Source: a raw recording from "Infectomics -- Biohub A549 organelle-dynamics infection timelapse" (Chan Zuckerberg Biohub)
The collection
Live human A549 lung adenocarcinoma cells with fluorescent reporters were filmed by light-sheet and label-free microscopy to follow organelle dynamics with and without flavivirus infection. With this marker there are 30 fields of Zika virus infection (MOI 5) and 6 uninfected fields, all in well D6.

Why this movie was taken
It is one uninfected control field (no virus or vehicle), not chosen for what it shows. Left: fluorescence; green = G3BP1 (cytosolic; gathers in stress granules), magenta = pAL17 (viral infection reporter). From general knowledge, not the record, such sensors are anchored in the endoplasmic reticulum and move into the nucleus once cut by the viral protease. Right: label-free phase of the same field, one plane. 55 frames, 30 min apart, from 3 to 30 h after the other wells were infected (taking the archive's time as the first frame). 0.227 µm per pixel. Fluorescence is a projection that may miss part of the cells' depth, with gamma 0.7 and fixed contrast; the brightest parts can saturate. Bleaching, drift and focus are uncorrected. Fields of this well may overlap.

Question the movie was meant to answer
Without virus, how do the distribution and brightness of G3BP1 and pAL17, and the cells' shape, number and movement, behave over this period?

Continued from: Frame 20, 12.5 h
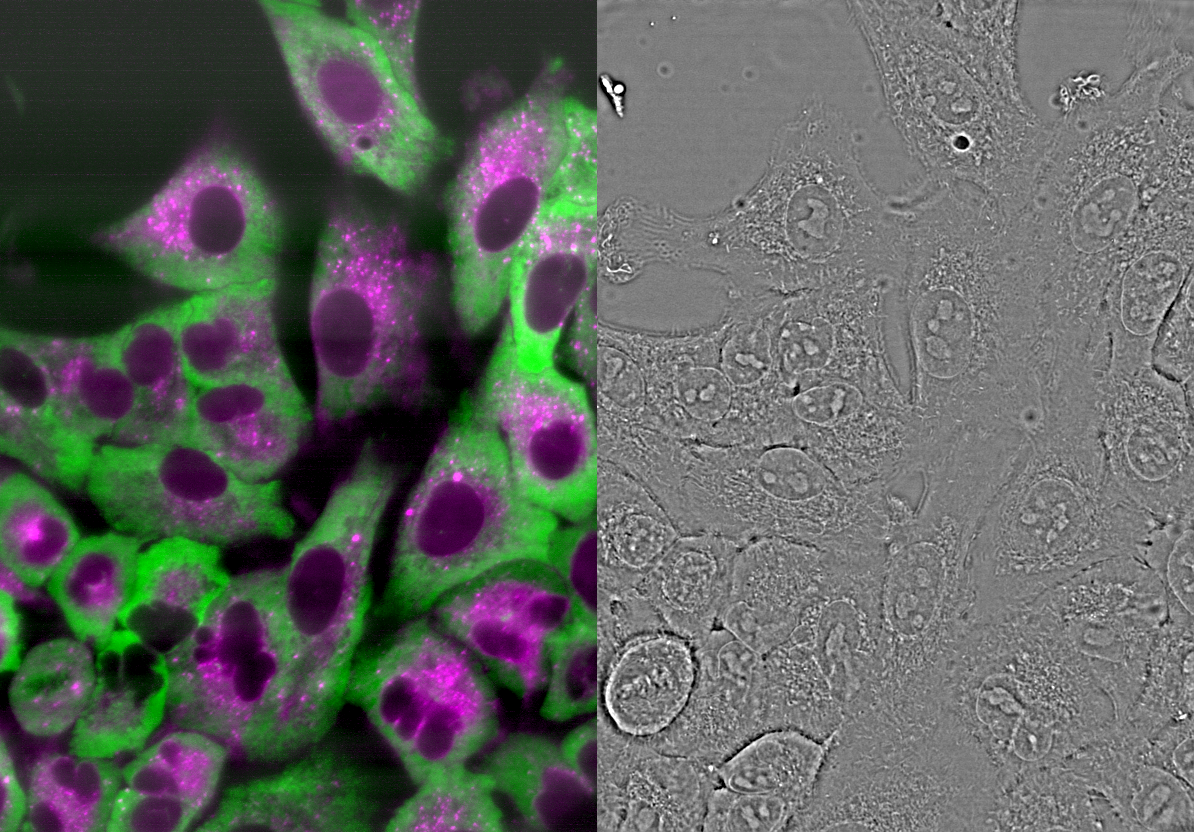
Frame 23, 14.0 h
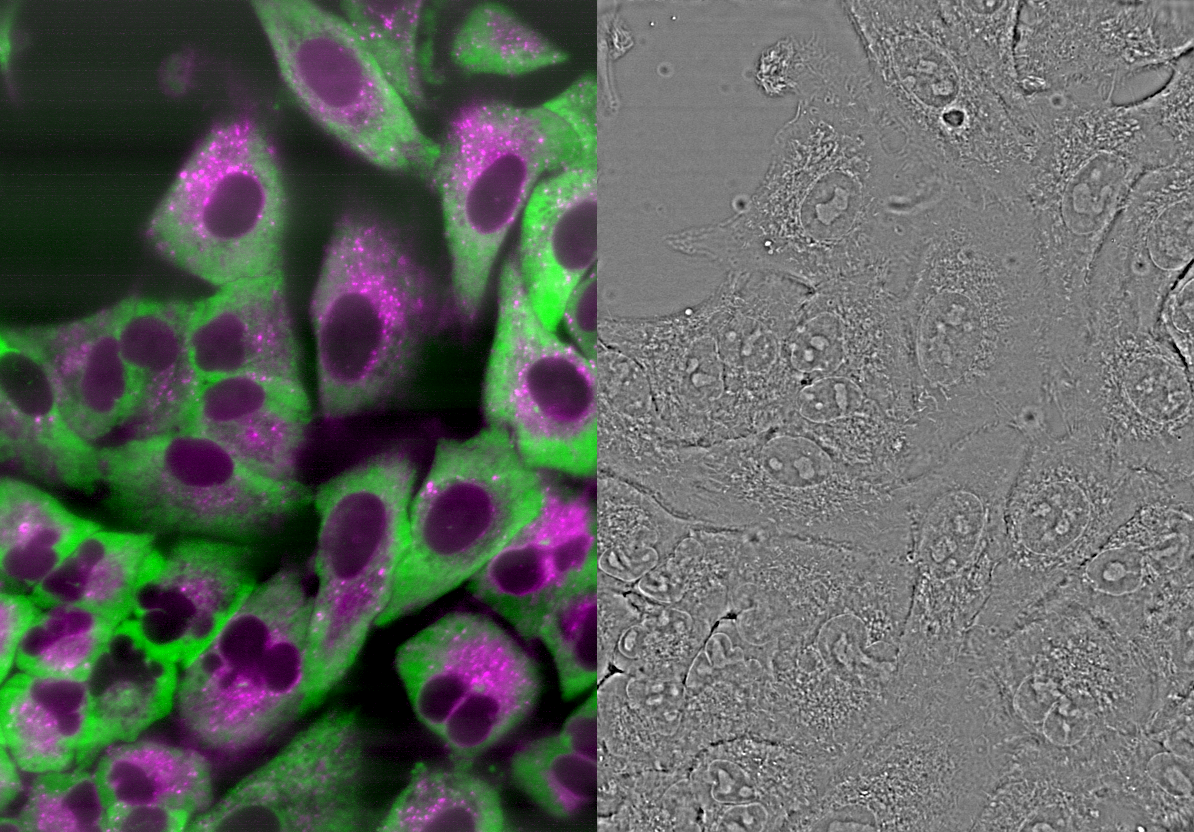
The rounded cell beside the last division also finishes mitosis, within half an hour of its spherical view. By 13.0 h it is two daughters with small nuclei and knobbly margins, and by 14.0 h they have flattened, with larger, indented nuclei that exclude G3BP1. Older misshapen nuclei do not round up as G1 proceeds. The G3BP1-rich pair again shows several petals at 13.0 h and is still lobed at 14.0 h, some four hours after its division. The central cell keeps its large lobes and small separate bodies, so those bodies may be micronuclei, while the shifting petals look more like a pliable multilobed nucleus.

The triangular cell repolarizes. Its side arm thins and retracts while a broad lamella opens upward by 13.5 h, becoming a ruffle-tipped arm by 14.0 h. Its pAL17 puncta shift from beside the nucleus to the side facing this new front, probably carried by reoriented microtubules.

Two neighbouring elongated cells shorten their leading arms and come into contact. The uppermost cell's vacuole widens to about 3.6 µm by 13.5 h and moves up to the nucleus. It no longer leaves a clear G3BP1 void at 14.0 h, yet phase still shows it as a ring, so it persists and G3BP1-containing cytoplasm probably overlies it. G3BP1 stays diffuse and nuclear pAL17 weak.

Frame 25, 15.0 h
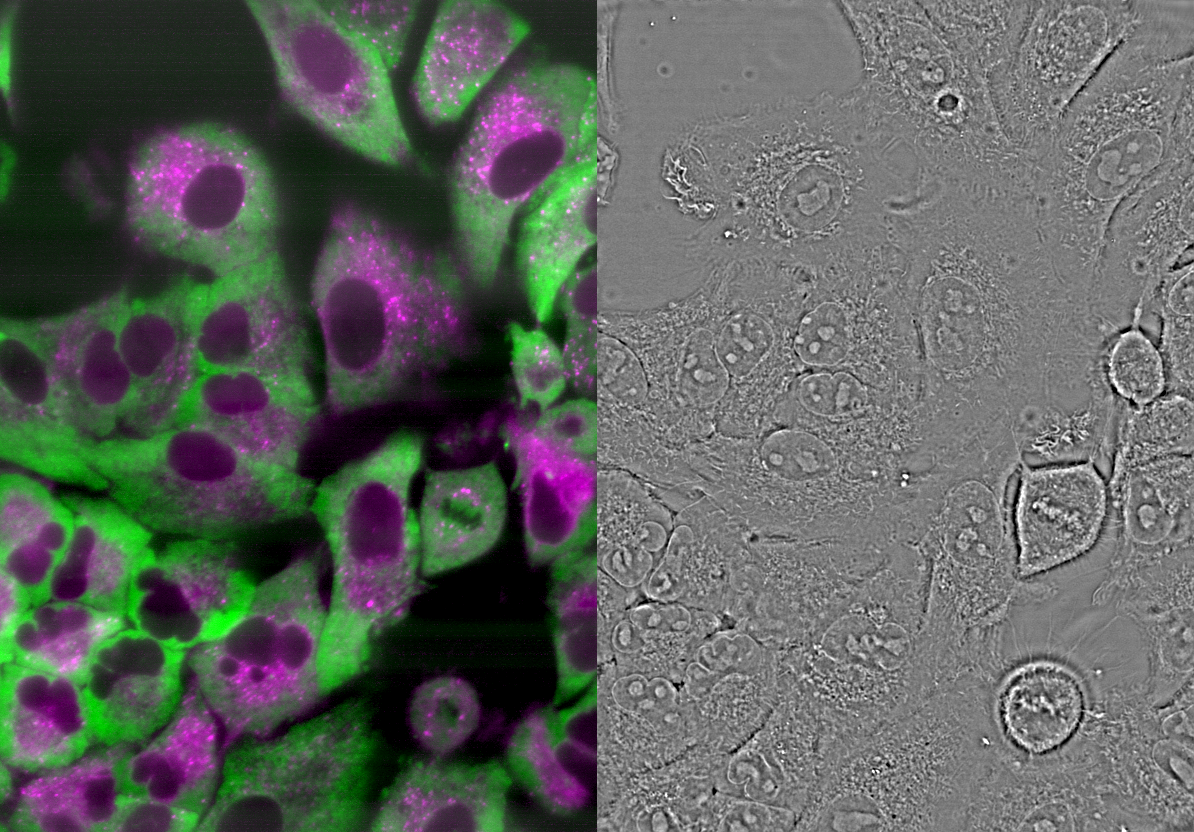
Three cells at the right of the sheet enter mitosis almost together, so proliferation continues. The cell at the field's edge has lost its nucleus and pulled in its margins by 14.5 h, leaving a thin strand to its upper neighbour. By 15.0 h two small cells, probably its daughters, lie there. The cell at the gap goes from an intact nucleus at 14.5 h to an aligned chromosome plate by 15.0 h, which excludes G3BP1. Its pAL17 puncta lie on both sides of the plate, probably gathered toward the spindle poles, which would help both daughters inherit them. The third cell, whose nucleus has been split into lobes since the first frame, rounds before envelope breakdown and is then a sphere with one central chromosome region. If the lobes mean extra chromosomes and centrosomes, it could divide with a multipolar spindle.

The triangular cell drops its upward arm and builds a crescent ruffle to the left. Its pAL17 puncta again face the new front, supporting organelle reorientation. The micronucleus-like bodies persist. G3BP1 stays diffuse, without stress granules.

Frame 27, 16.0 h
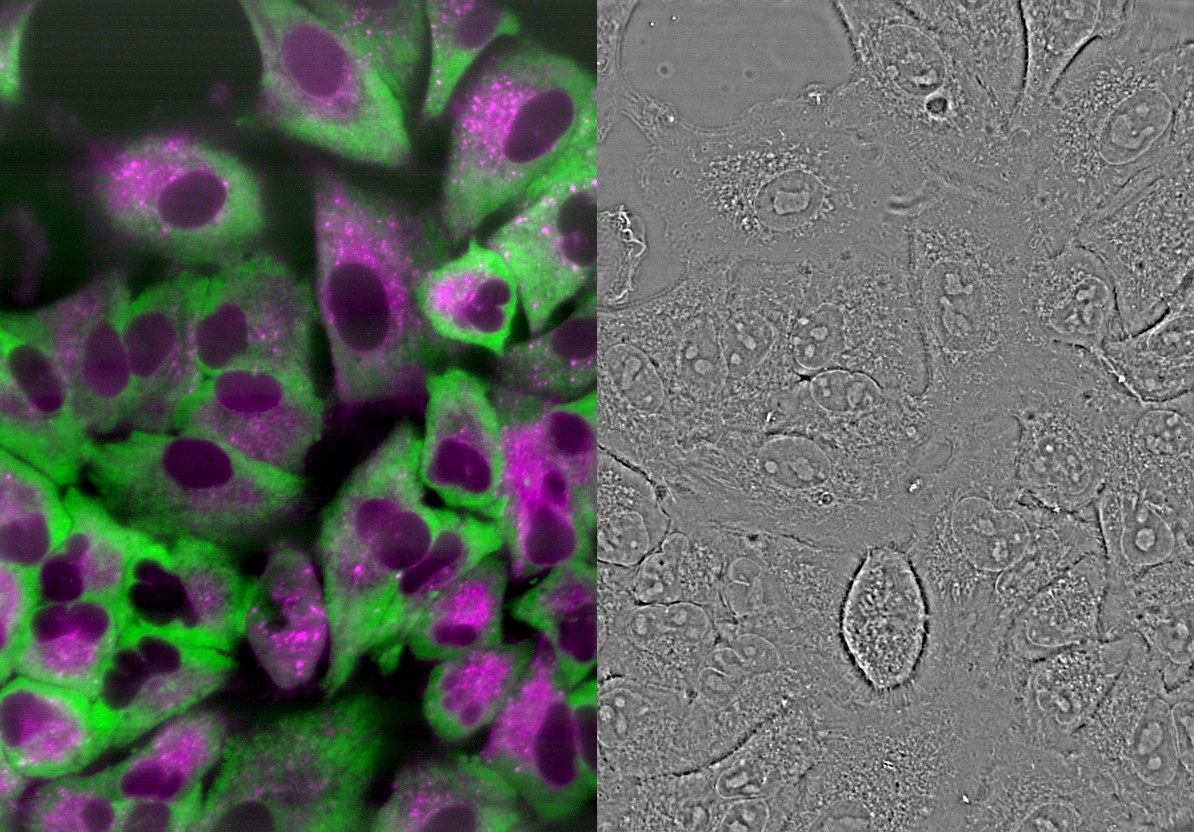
Three more divisions are completing as a fourth cell probably enters mitosis. By 15.5 h the metaphase cell at the gap has two daughters, one with a split, poorly cleared nucleus that by 16.0 h has consolidated into one G3BP1-excluding nucleus. The sphere becomes two round daughters, which then flatten. It therefore divided two ways, against the multipolar spindle I raised, although one daughter's nucleus is still fragmented. The daughter at the right edge re-forms a bilobed nucleus, so lobing is common soon after division, but only the gap cell's daughter has resolved it so far.

The central cell, which has carried a lobed nucleus and micronucleus-like bodies since the first frame, still has them at 15.5 h. By 16.0 h it is a thick spindle shape without nuclear outlines, and an irregular G3BP1-free patch probably marks condensed chromosomes. Neighbours may be limiting its rounding; without blebs, death is less likely. Those bodies evidently did not block mitotic entry, and could be reincorporated, the minority fate for micronuclei in one HeLa study (PMC7502055).

The triangular cell swaps its crescent ruffle for a thin, broad lamella that narrows the upper gap to a smooth-edged opening. Stress granules remain absent.

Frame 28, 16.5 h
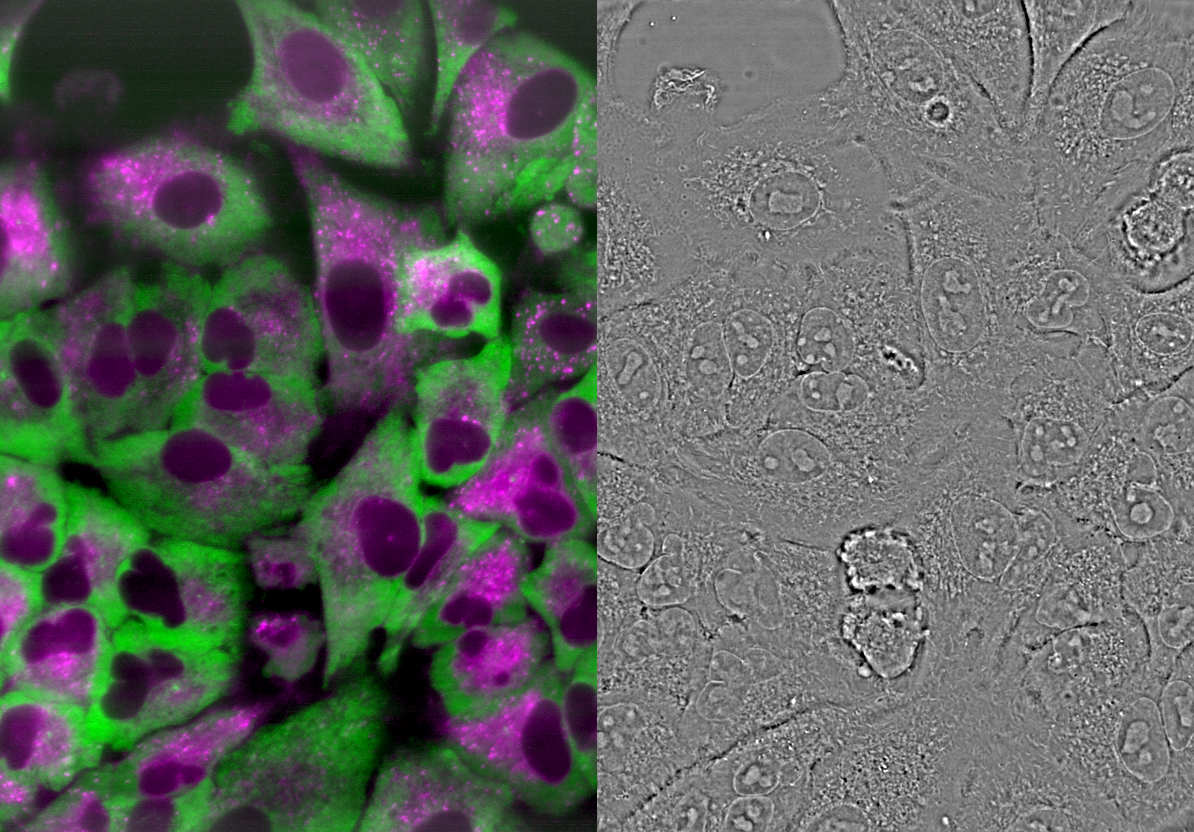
The spindle-shaped cell was indeed in mitosis: by 16.5 h it has become two daughters, so neither crowding nor the separate bodies in its former nucleus stopped anaphase or cleavage, and death is no longer a likely reading. Both daughters have the knobbly margins seen after earlier cleavages and small nuclei that have not cleared G3BP1. The lower daughter carries more pAL17 puncta, matching their concentration in that half of the mother beforehand, so inheritance seems to follow position rather than exact counting. Whether the micronucleus-like bodies were reincorporated cannot yet be judged.

At the upper right edge, a cell that was flat half an hour ago is now rounded into two lobes, one a small G3BP1-containing sphere. Cleavage is likely, but a large bleb is possible.

A pAL17-rich cell, new to the field, crawls in from the left behind the ruffle seen there at 16.0 h and begins to fill the upper gap from that side, while a ruffle lies at the triangular cell's upper margin. Elsewhere G3BP1 stays diffuse, without stress granules, and interphase nuclei stay low in pAL17.

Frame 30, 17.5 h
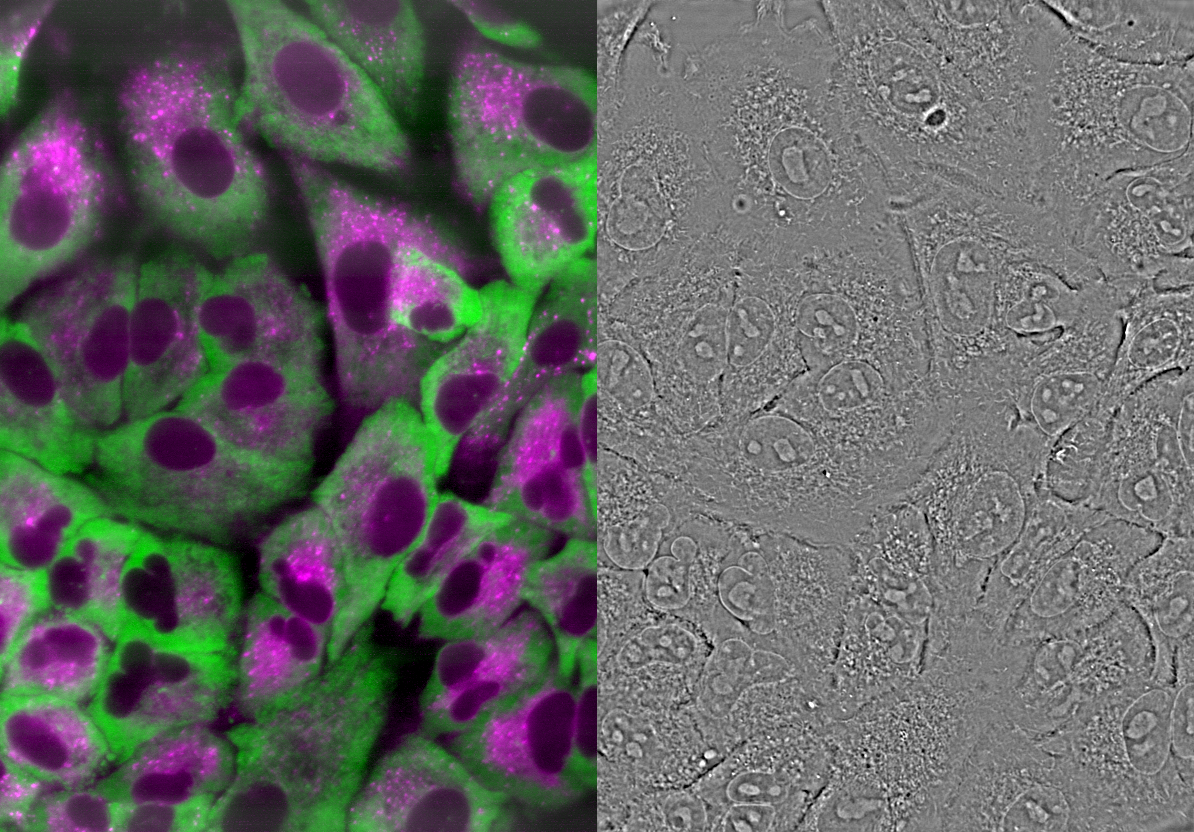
The cells are restoring interphase shape after division while margin cells cover the remaining open substrate. The spindle-shaped cell's daughters flatten within an hour, and their nuclei exclude G3BP1 by 17.0 h, so envelopes have probably resealed and import resumed. Both nuclei are still lobed at 17.5 h, leaving the fate of the mother's separate bodies unresolved. Both daughters now carry dense pAL17 puncta, so my earlier reading of unequal inheritance was probably distorted by their height. The rounded cell at the right edge respreads with a lobed nucleus, favouring division over a large bleb, though its sister may lie outside the field.

The triangular cell advances upward, its pAL17 puncta again facing the front, and a thin lamella closes most of the upper opening. The G3BP1-rich small daughter slides onto its pAL17-rich neighbour's margin while the cell below extends an arm to meet it. G3BP1 brightens smoothly at that contact, probably from cell thickness rather than stress granules. Nuclear pAL17 stays low; its slight field-wide rise at 17.5 h also appears in other fields, so it comes from imaging and not from cut sensor.

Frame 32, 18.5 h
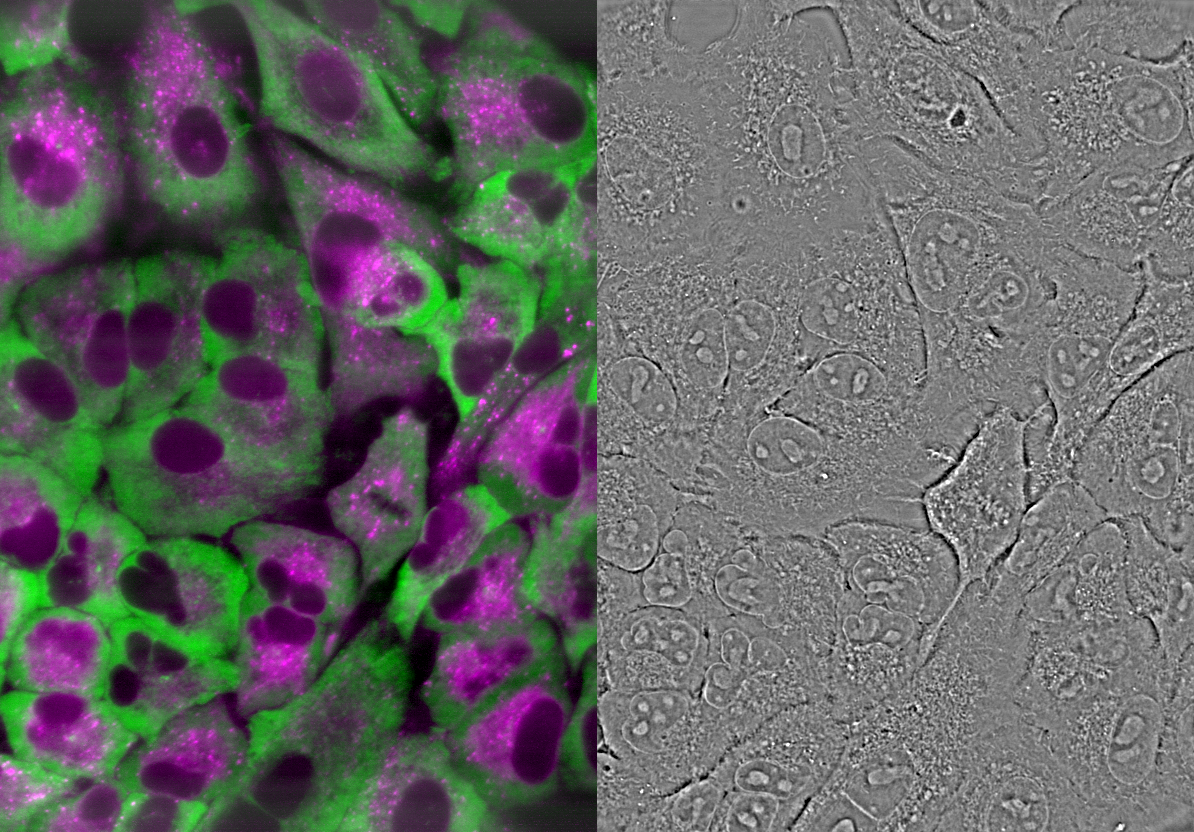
The large cell bordering the lower gap enters mitosis, passing in under half an hour from an intact, rounder nucleus at 18.0 h to an aligned or nearly aligned chromosome plate. By 18.5 h the nuclear outline is gone and G3BP1 fills its place except for a narrow central bar, with pAL17 puncta largely on both sides, the pattern seen before. The cell has shrunk sharply but is still angular and tailed, with fine retraction fibres at its left margin: probably focal adhesions disassemble unevenly, so remaining anchors delay rounding. Its withdrawal reopens the gap its neighbours had covered.

The G3BP1-rich small daughter slides further over its neighbour. pAL17 rises over the neighbour's nucleus beside that overlap, while the exposed part stays low, so overlying cytoplasm explains it better than cut sensor. A compact lower-left cell's nuclear area also brightens, though phase shows nucleoli; overlap is likely but unproven.

The spindle-shaped cell's daughters keep multilobed nuclei. Stress granules remain absent.

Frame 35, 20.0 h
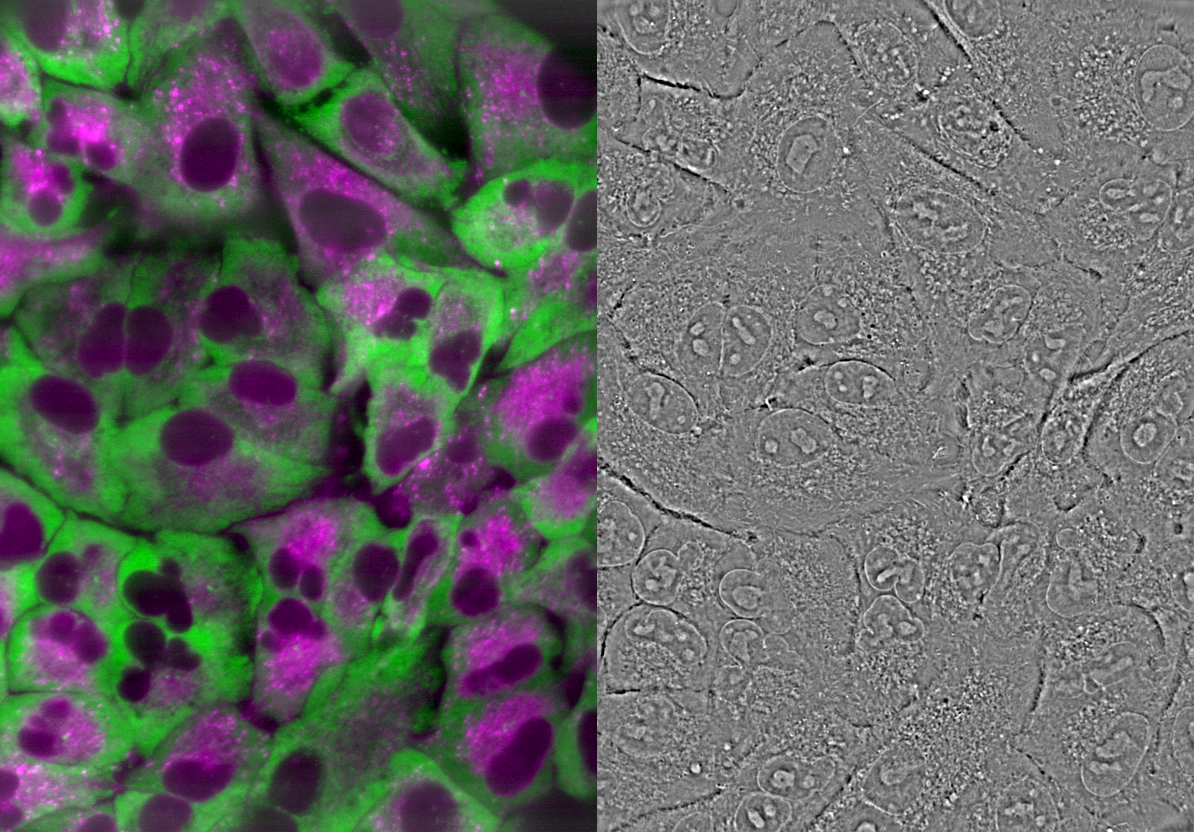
Three cells at the gaps and upper sheet divide within 90 minutes, so proliferation remains brisk as open substrate fills. The metaphase cell at the lower gap splits by 19.0 h, and its daughters flatten back over the space by 20.0 h, with large nuclei excluding G3BP1. The uppermost cell contracts into a diamond without a nuclear outline, then gives two daughters by 19.5 h. The pAL17-rich cell at upper left is caught earlier: at 19.0 h a pAL17 cluster sits in a nuclear notch, probably at centrosomes indenting the envelope before breakdown. By 19.5 h the cell has rounded around condensed chromosomes, and by 20.0 h there are two daughters with lobed, G3BP1-excluding nuclei, so lobing again appears early.

The small G3BP1-rich cell slides off its neighbour, whose whole nucleus returns to low pAL17; the compact lower-left cell's nucleus also darkens, leaving G3BP1-free lobes. Both support overlying cytoplasm over cut sensor. Stress granules remain absent.

